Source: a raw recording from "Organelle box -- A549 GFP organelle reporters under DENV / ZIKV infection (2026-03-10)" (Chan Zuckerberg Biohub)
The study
Live A549 human lung adenocarcinoma cells, each well carrying one GFP-tagged organelle marker, were imaged in 3D every 6 h on a spinning-disk confocal, uninfected or infected with Dengue or Zika virus. With this marker there are 31 uninfected fields (wells A3, B3), 16 Dengue (C3) and 15 Zika (D3).

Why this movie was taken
It is one uninfected control field, from well B3, for comparison with the infected wells; it was not chosen for what it shows and may be uneventful. Left: GFP-tagged ACTB, a marker for the actin cytoskeleton, as a maximum projection that may not span the cells' whole depth (gamma 0.7, fixed contrast; the brightest parts can saturate). Right: label-free phase reconstructed from brightfield, one plane. 0.353 µm per pixel. Only 4 frames, at 0, 6, 12 and 18 h after the first, so cells can move, divide or detach unseen between them. No channel reports infection, and bleaching, drift and focus were not corrected. Fields of one well may overlap and are not independent replicates.

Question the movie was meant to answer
Without virus, what do the ACTB signal, cell shape and cell number do over 18 h, as a baseline for the infected wells?

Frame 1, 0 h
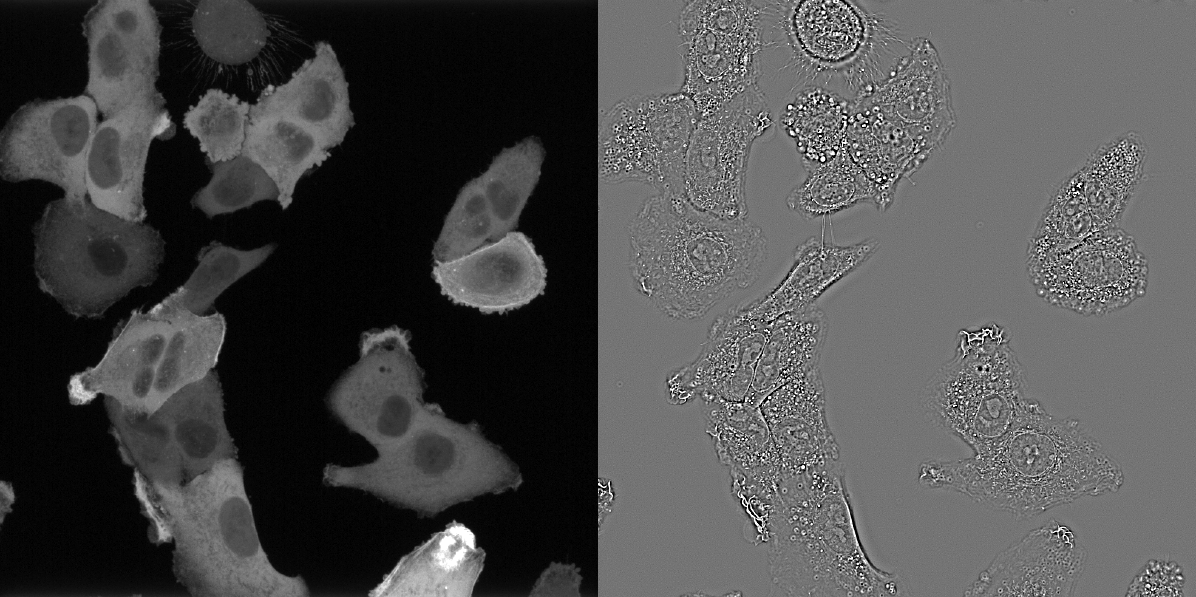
These A549 cells are epithelial tumour cells that crawl, adhere to neighbours and divide by remodelling actin. Actin monomers assemble into branched networks that push the edge outward, while myosin pulls on cortical filaments and bundles to retract and shape the cell. GFP-ACTB reports both pools, so the even cytoplasmic signal probably includes much unassembled actin, and the nuclei stand out as darker because they hold less of it.

At the start the culture is sparse, with small islands and open substrate to spread into. Most cells are flat and attached, and actin concentrates in ruffled caps at a few free edges, as on the upper cell of the central pair, suggesting local protrusion, though one frame gives no direction. A brighter cell to its upper right has an actin-rich cortex, including along its neighbour. Brightness differs severalfold between cells, probably through unequal tag expression as well as cell thickness.

One cell at the top edge has rounded up, lacks a distinct dark nucleus and is held by radiating retraction fibres. That fits mitosis, but without a DNA marker detachment remains possible. The later frames will test how much shape, actin and cell number change without virus.

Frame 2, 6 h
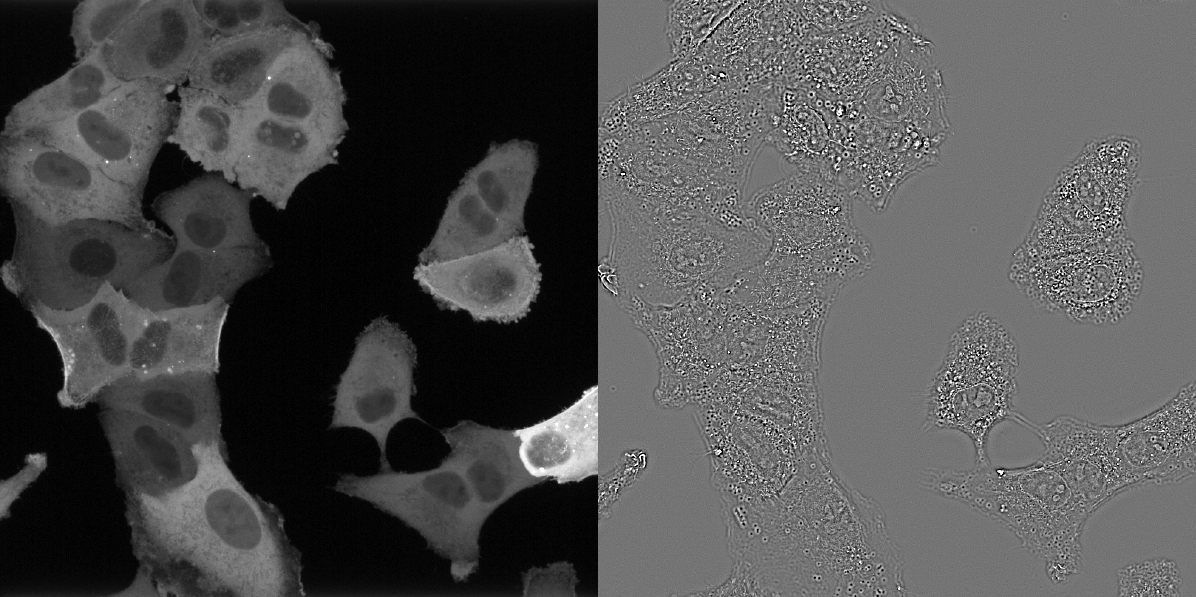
The cells are spreading and rearranging their contacts, so the separate islands on the left have joined into a nearly continuous sheet with one small gap. Dim cells now bridge the former space between islands, probably through actin-driven protrusion and new adhesions.

The central pair did the opposite. The upper cell pulled away from its neighbour and remains joined by thin tethers, while its bright ruffled cap became a broader, spiky margin. Its front advanced only a little, so much of the new gap probably came from contraction and remodelling at the shared side. The lower cell body now holds two adjacent nuclei without a clear actin boundary, which fits an unseen division or a binucleate cell.

The rounded cell is gone and flat, nucleated cells occupy its place, favouring mitosis over death, though identity across 6 h is uncertain. The very bright cell now touching the lower body may be the one from the bottom edge or a newcomer. The right-hand pair barely changed, so motility varies between cells without virus.

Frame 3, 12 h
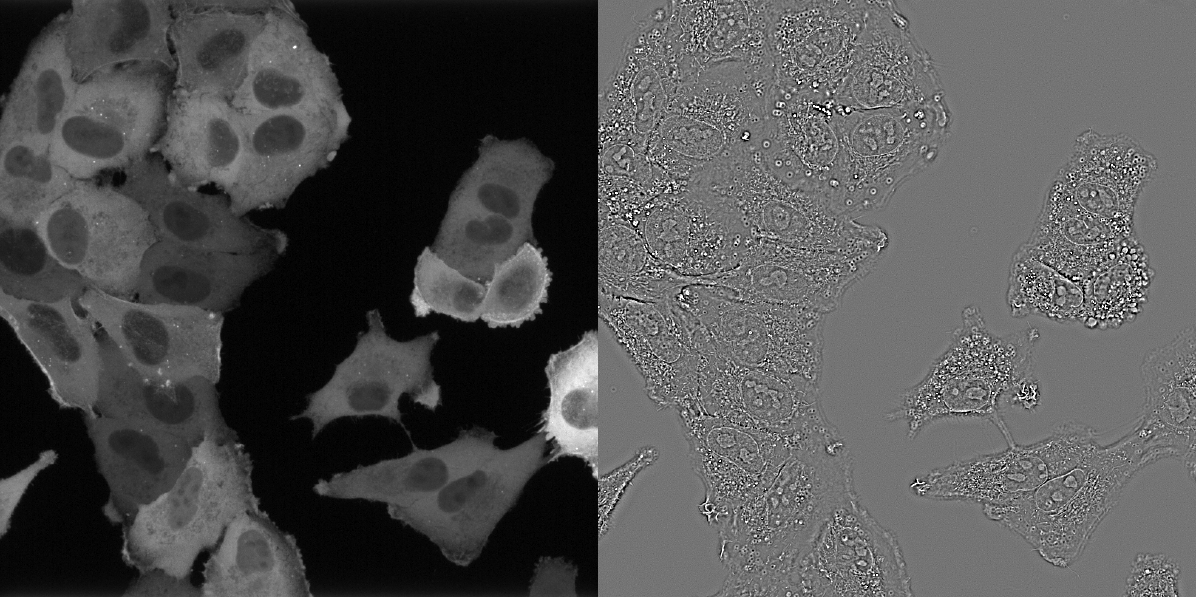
Cells are probably dividing in two places. In the right-hand pair, two similarly bright cells, each with one nucleus, replace the bright lower cell, separated by a boundary visible in both channels. They keep the scalloped, actin-rich outer margin that the single cell already had, so this rim is not specific to respreading after division. At the bottom of the left sheet, the bright cell that had the largest nucleus, about 290 µm², is likewise replaced by two similarly bright cells with smaller nuclei. Both mitoses went unseen, and a cell entering from the bottom edge cannot be excluded there.

The dim right-hand body above the bright pair still shows two nuclei without a sharp boundary, so a binucleate cell and two closely pressed cells both remain possible.

The central upper cell has lost its broad front and become multipolar, with several short protrusions and only a thin tether to its neighbour. Without one dominant front, it has moved little. The very bright cell has drawn back toward the field edge, leaving spiky fibres toward the lower body, which suggests retraction against lingering adhesions.

In the left sheet, cells have nearly closed the gap, and the bright two-nucleus body has resolved into two cells with a dimmer one between them, so contacts keep rearranging.

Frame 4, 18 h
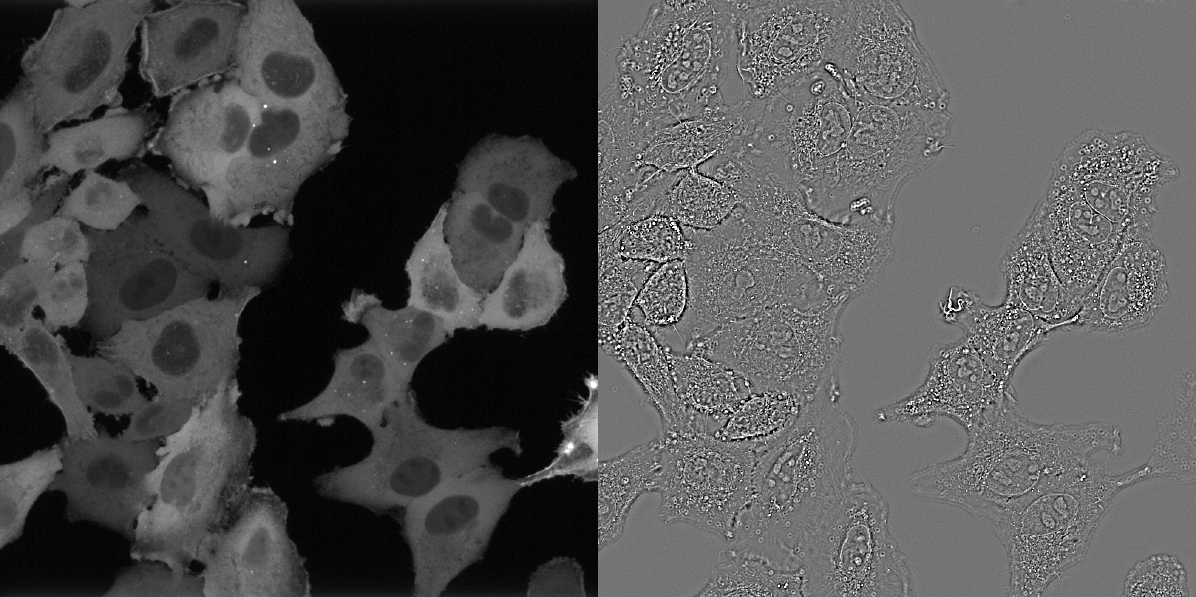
Several more cells have probably divided. The central upper cell is replaced by two similarly dim cells, each with one nucleus, so its multipolar shape may have preceded division. In the left sheet, two broad bright cells have given way to four compact ones of similar brightness, with small nuclei and thick, high-contrast edges in phase. The dim cell below them has likewise been replaced by two small cells that match in brightness. These fit daughters not yet fully respread, although crowding or arrivals from outside the field could contribute. Gaps have opened around the compact cells and near the top, so the sheet loosens locally as its cells contract.

One probable central daughter now touches the bright right-hand pair, and the lower body has extended up to meet them, replacing the thin tether with broad contact. The lower body's two nuclei now lie in lobes separated by an edge in ACTB and a notch in the outline, which argues for two cells. A sharp curved edge also runs between the two nuclei of the dim right-hand body, with brighter cytoplasm on one side. It is therefore more likely two closely pressed or overlapping cells than one binucleate cell.

The bright daughters have spread along its flanks, gaining about a quarter in area and losing most of their scalloped rims. The very bright cell has drawn away, leaving a tapered, actin-rich tail on the lower body, probably a contracting attachment.

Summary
A549 cells remodel actin to spread, adhere, crawl and divide. At 0 h they formed sparse islands, with actin-rich ruffled caps at a few free edges and one rounded, probably mitotic cell. By 6 h the left islands had merged into a sheet, the central upper cell had pulled back from its neighbour but stayed tethered, and flat cells occupied the rounded cell's place. By 12 h one bright right-hand cell and one bright cell at the bottom of the left sheet had each probably divided, while the central upper cell had become multipolar. By 18 h that cell too was replaced by a similar pair, which connected the right-hand group to the lower body. In the left sheet, three more cells had probably given way to six small, compact ones, with gaps around them, so contacts loosened as well as formed. The bright right-hand daughters spread and lost most of a scalloped rim that their mother had already carried. Actin-rich edges thus came and went with local spreading and retraction, while the culture grew denser. Forces and adhesions were inferred, not measured.

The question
The movie answers it partly. Cell number rises: by eye, visible nuclei go from about 22 at 0 h to about 30 at 18 h, although migration across the borders and overlapping cells blur the count. Cells cover 38% of the field at 0 h and 59% at 18 h; two other uninfected fields also fill in, from about 45% to 60 and 66%. The clearest probable divisions lie between 6 and 12 h (two cells) and 12 and 18 h (the central cell and about three in the left sheet). Shape varies without a common trend, and no cell clearly dies. ACTB remains largely diffuse, with changing rims. Its median within cells falls about 12% here, but falls in one of the other two control fields and rises in the other, so no shared trend appears. Saturation, bleaching and possible incomplete depth prevent firmer intensity claims. Four frames and a few fields cannot give a baseline division rate or show any virus effect.

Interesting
1. The dim right-hand body shows two adjacent nuclei in all four frames, and at 0, 6 and 12 h it looks like one binucleate cell. At 18 h a sharp ACTB edge runs between the nuclei, so it is probably two closely pressed or overlapping cells. Confidence is moderate; earlier frames cannot tell whether they were separate throughout. Diffuse ACTB alone can therefore overcount binucleate cells, and a membrane label with thin optical sections would settle it.

2. ACTB brightness differs severalfold between cells, yet probable daughters resemble each other at 12 and 18 h. Expression level may be inherited over at least a few hours, although shared cytoplasm alone could explain this, and similar brightness was itself one reason for pairing them. Confidence is low to moderate; continuous lineage tracking with a volume marker, plus total actin staining, would test it independently.

3. Compact cells appear in the left sheet at 18 h as gaps open around them. Recent division is the best explanation, because the small cells match in number and brightness the broad cells they replace, but contraction or crowding may add to it. Confidence is moderate; imaging every few minutes with a cell-cycle reporter would show whether neighbours lose contact when a cell rounds up.

